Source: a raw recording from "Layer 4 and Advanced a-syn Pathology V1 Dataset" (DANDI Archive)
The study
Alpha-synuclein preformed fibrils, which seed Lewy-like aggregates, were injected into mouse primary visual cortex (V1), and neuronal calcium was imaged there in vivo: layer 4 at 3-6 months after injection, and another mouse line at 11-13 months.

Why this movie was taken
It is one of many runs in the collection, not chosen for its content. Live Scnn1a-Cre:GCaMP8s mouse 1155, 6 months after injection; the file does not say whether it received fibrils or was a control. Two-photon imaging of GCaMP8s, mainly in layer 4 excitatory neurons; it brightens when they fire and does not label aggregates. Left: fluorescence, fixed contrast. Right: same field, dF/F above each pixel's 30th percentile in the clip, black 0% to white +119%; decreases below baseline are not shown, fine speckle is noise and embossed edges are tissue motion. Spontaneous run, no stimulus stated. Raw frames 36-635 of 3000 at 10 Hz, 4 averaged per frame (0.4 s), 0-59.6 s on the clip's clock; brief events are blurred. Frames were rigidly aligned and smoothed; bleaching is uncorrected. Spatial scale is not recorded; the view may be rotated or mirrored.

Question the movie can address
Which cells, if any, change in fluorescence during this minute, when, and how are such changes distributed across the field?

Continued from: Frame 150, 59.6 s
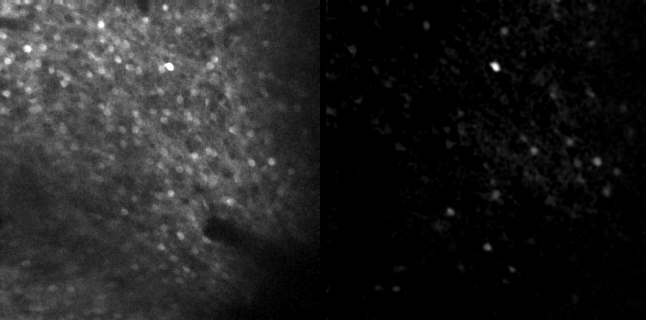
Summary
Layer 4 excitatory neurons combine thalamic and recurrent cortical input. When they fire, calcium enters, GCaMP8s brightens, and the signal falls as calcium is cleared. With no stimulus stated, this network stayed sparse for the whole minute: a small minority of labelled somata was raised at once, most between about 25 and 45 s and fewest in the last 5 s, and the leaders kept changing. Some cells showed transients of a second or two, while others stayed raised for many seconds, probably through repeated firing. Lulls came near 12 and 49 s.

The tissue also moved. The fine texture of resting tissue changed lastingly at about 12.4-13.6, 22.4, 25.6, 28.4, 29.2 and 51.2-52.0 s, and drifted between 47.6 and 50 s. Several of the most abrupt handovers, at 22.4, 25.6 and 29.2 s, and the joint dimming at 28.4 s fall on these moments, so a changed focal plane probably produced part of them. Diffuse rises of about 10% at 19.6 and 26.4 s came and went with the texture unchanged, and the one at 22.4 s collapsed by 22.8 s without the plane returning; brief neuropil input fits these best.

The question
Partly answered. Many individual neurons change, at staggered times and scattered through the labelled tissue, with small local clusters but no synchronous event or spreading wave. The best evidence is cells that change while the resting texture is steady or against their surroundings: the bursts at 1-7 s, the touching pair at 31.2-37.2 s, the diverging neighbours at 44.0 s, and the single riser at 28.4 s. Groups that appear together at a texture change, weak rises and thin processes are uncertain. Averaging hides spike timing, decreases are not displayed, and the vessel shadow and dim flank cannot be judged equally. Nothing here can be linked to fibrils or aggregates.

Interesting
1. Some neurons recur. The strongest cell at 0 s leads again at 59.6 s, and several others are raised at 19.6, 28.0 and 38.4 s but not at either end. This could mean preferred ensembles or high excitability, but the resting texture at the two ends is also more alike than either is to mid-minute, so a plane shift may decide which cells are seen. I am fairly sure of the recurrence, not its cause. Cell bodies are usually held to change little with shifts of a few microns [PMC7318612], which is why this needs testing: analyse all 3000 frames, register them to a z-stack, and add a static structural marker.

2. Touching or adjacent neurons often diverge (31.2-37.2, 44.0 s). They probably differ in input or excitability. I am fairly confident, since the texture was steady then. Test: compare pairwise correlation with distance after neuropil correction, then map shared inputs by paired recording or holographic stimulation.

3. Diffuse signal ends abruptly and repeatedly. At 20.0, 22.8 and 26.8 s brief shared input, perhaps linked to arousal, is more likely than movement; at 28.4 s a focus change coincides, and by 43.6 s only about half was lost. Test: image faster with a calcium-insensitive fluorophore while tracking pupil and running, and compare with soma-targeted GCaMP.

